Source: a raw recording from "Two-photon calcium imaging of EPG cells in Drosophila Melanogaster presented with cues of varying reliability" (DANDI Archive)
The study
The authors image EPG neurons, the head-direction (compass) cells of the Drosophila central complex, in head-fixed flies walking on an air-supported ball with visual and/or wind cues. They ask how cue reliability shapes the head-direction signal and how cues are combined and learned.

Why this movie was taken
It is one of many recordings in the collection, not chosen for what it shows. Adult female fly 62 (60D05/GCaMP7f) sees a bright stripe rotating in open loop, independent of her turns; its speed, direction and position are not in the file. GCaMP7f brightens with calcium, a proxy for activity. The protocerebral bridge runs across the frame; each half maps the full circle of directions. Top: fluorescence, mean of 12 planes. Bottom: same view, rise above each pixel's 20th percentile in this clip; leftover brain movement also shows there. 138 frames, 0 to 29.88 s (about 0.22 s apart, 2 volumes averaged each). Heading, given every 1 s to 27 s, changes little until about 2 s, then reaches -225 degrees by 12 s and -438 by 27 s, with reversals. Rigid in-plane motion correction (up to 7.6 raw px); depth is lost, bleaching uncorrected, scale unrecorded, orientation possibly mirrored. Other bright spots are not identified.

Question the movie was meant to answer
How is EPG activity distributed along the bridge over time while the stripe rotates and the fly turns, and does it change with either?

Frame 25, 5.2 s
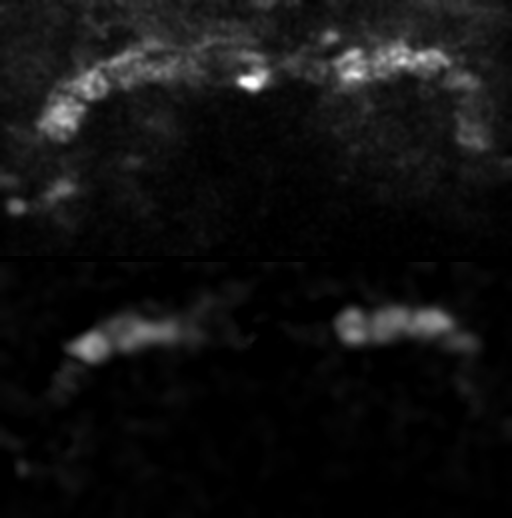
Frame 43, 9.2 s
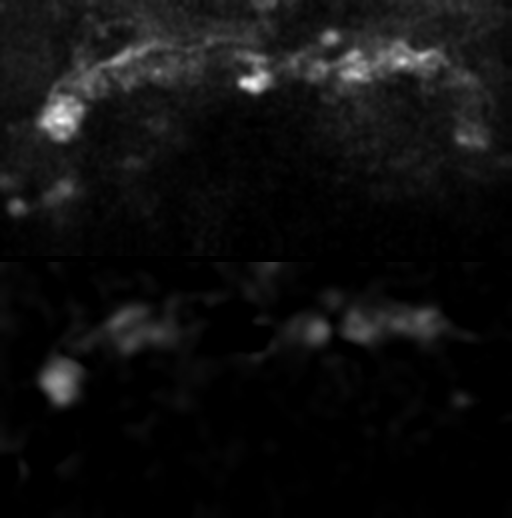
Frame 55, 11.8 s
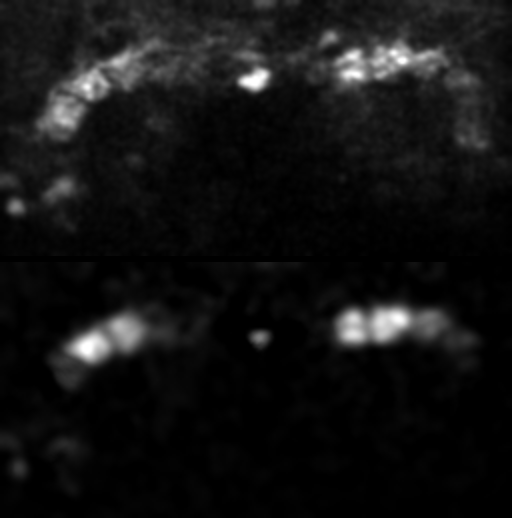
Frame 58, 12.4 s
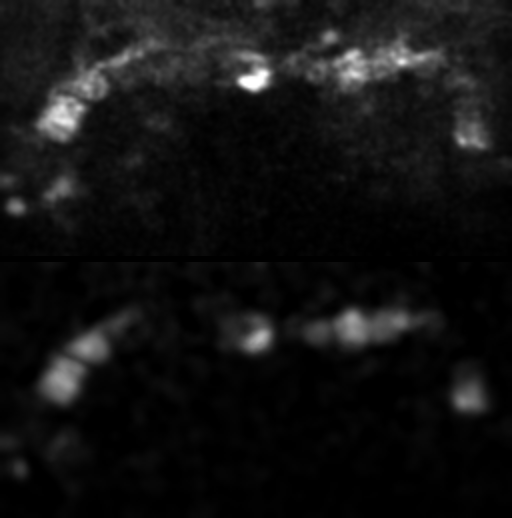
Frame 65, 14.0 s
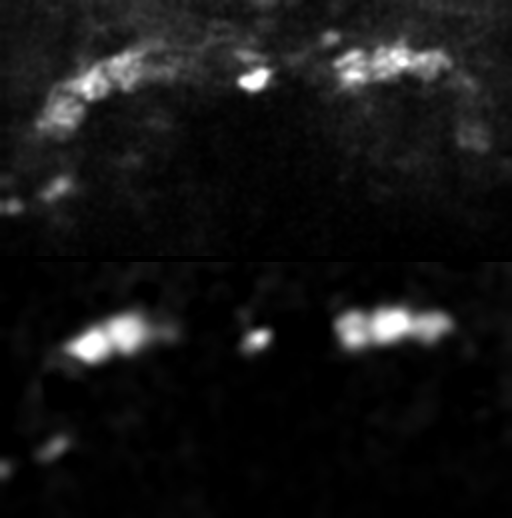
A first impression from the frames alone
The map's edge is re-excited about every 1.9 s while the main bump often does not travel. Frames: edge activity returns at a nearly fixed interval (for example near 7.4, 9.4, 11.1, then 18.8, 20.7, 22.7, 24.6 s), whether the bump swings, seems to make a lap (16.8 to 18.8 s), or stays put (after 26.8 s). Known: a ring attractor can follow a rotating cue, ignore it, or be pulled by it in part. Inference: the open-loop stripe probably sets the rhythm without capturing the bump. That would be partial entrainment, in which clock-like input shows through in EPG calcium although the compass does not rotate with it. Her 1 s headings show no clear alternation at this pace.

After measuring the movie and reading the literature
Spinning stripe seems to rock fly compass activity
In one fly shown a bright stripe circling at an unrecorded speed, compass-cell activity alternated between two neighbouring parts of the map about every 1.9 seconds, close to a lap time used in the study, with almost no net turn of the compass; one of three other flies did likewise and two others' compass activity circled.

What could not be tested comes first: the file holds no stripe position or speed and only one-second headings, so the cause is inferred.

EPG neurons hold a bump of activity standing for heading, repeated in each half of the protocerebral bridge. The reader saw the edge of this map return about every 1.9 s. It does: the medial partner glomerulus peaks 15 times at 1.92 s with an SD of 0.15 s, against an AR(1) null at p = 0.002. The estimate is 0.520-0.529 Hz over 24 analysis choices. The description needs narrowing. At 11 of 14 edge peaks the centre dims, so activity alternates between neighbouring parts of the map; at 3 of 14 the edge lights beside a persisting bump. Over 13.7 cycles the decoded bump gains only 0.39 lap.

Could processing make this? Averaging two volumes gives a 0.22 s step, ample for 1.9 s. Baseline subtraction was avoided by measuring the upper panel. Averaging 12 planes hides depth movement, but that should not make edge and centre alternate in both halves. The 30 s excerpt holds about 15 cycles and limits frequency precision.

Is the stripe the clock? Probably. The paper lists 180 and 200 deg/s among its speeds, and fly 66 has nearly the same frequency. In two other flies the bump circles at 184.7 and 92.6 deg/s, 3% above listed speeds. Yet 187-190 deg/s equals neither fast setting, scaled or not. Fly 62's swing does not favour the circling flies' direction. Fly 66 is only partly alike: it first moved 1.49 laps in 5 s and swings twice as far. The same fly's other trial lacks the rhythm, but its stripe speed is unknown. So rocking is seen in 2 of 5 open-loop movies, circling in 2 and neither in 1.

Turning is the rival to watch. Flies 30 and 63 turn at their bump's rate; fly 62 shows no such component, but the test reliably finds only swings of about 30 degrees amplitude. A second question stays open: the pattern is mainly standing, so the stripe may gate activity locally instead of pulling the represented direction. My test could not separate these.

A published ring attractor model makes the bump oscillate when a cue moves too fast against a self-motion signal. What is left is a measured case in calcium, not a new mechanism. The source's Extended Data Fig. 7 shows open-loop rotation and could not be viewed; it may already contain this. Stripe position and full-rate yaw would decide.

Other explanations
(1) Stripe-timed gating: ring-neuron inhibition dims the centre and unmasks the edge, with little shift of the represented direction; about 35%. For: mostly standing pattern, 3 of 14 edge peaks without a centre dip, total signal varies by about 20% over the cycle. Against: matched bridge halves, edge-centre antiphase in 11 of 14, a second spatial component above background.
(2) Her own rhythmic turning, spontaneous or evoked by the stripe; about 12%. For: flies 30 and 63 turn at their bump's rate; fly 66 perhaps (20 deg, p = 0.055). Against: only 6 deg in fly 62. Limit: injected swings of 30 deg amplitude were found in 99 of 100 runs, 20 deg in 57, 15 deg in 7, so small turning swings are not excluded; the bump's amplitude is about 50 deg.
(3) Intrinsic network oscillation; about 6%. Against: similar frequency in 2 flies, not in the same fly's other trial (stripe speed unknown).
(4) Motion, depth change or processing; about 2%. Edge-centre antiphase is hard to get this way, but depth cannot be checked after averaging planes.
(5) A stripe at about 95 deg/s with two pulls per lap; possible within the stripe hypothesis, about 5%. No strong 0.26 Hz peak in fly 62.

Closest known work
Nearest: PMC11365315 (opened), a ring attractor model in which, with a self-motion signal present, a cue that moves too fast is not followed and the bump 'oscillates between the two signals'. Same: incomplete capture with oscillation. Differs: simulation, with alternating tracking rather than a mainly standing swing with no net turn.
PMC12321575 (opened in part): source; cue weighting and individual differences; Extended Data Fig. 7 not viewable.
PMC5440168 (opened, keyword passages): EPG bump updated by angular velocity in darkness; no match for 'open loop'.
PMC12724720 (opened, keyword passage): plasticity of visual inhibition onto EPG; closed-loop stripe in the passage found.
PMC9286743, PMC5328262, PMC11349202 (not opened): models combining landmarks and self-motion.
What is left as new: a measured rocking of EPG calcium near a protocol lap rate in 2 of 5 movies, subject to Extended Data Fig. 7 and older imaging papers that could not be read here.

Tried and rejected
Chance periodicity: AR(1) null p = 0.002. In-plane motion or background as cause: unlikely. Large heading swings at 0.53 Hz: not found; limit about 20-30 deg amplitude. Extra edge bump beside an unmoving one as the general rule: 3 of 14 peaks only. Exact match to 180 or 200 deg/s: failed. Drag in the circling flies' direction with snap-back: not supported (index -0.39; velocity skew -0.25). Singular-value test of shift against gating: inconclusive, because a circling fly scores as low as fly 62.

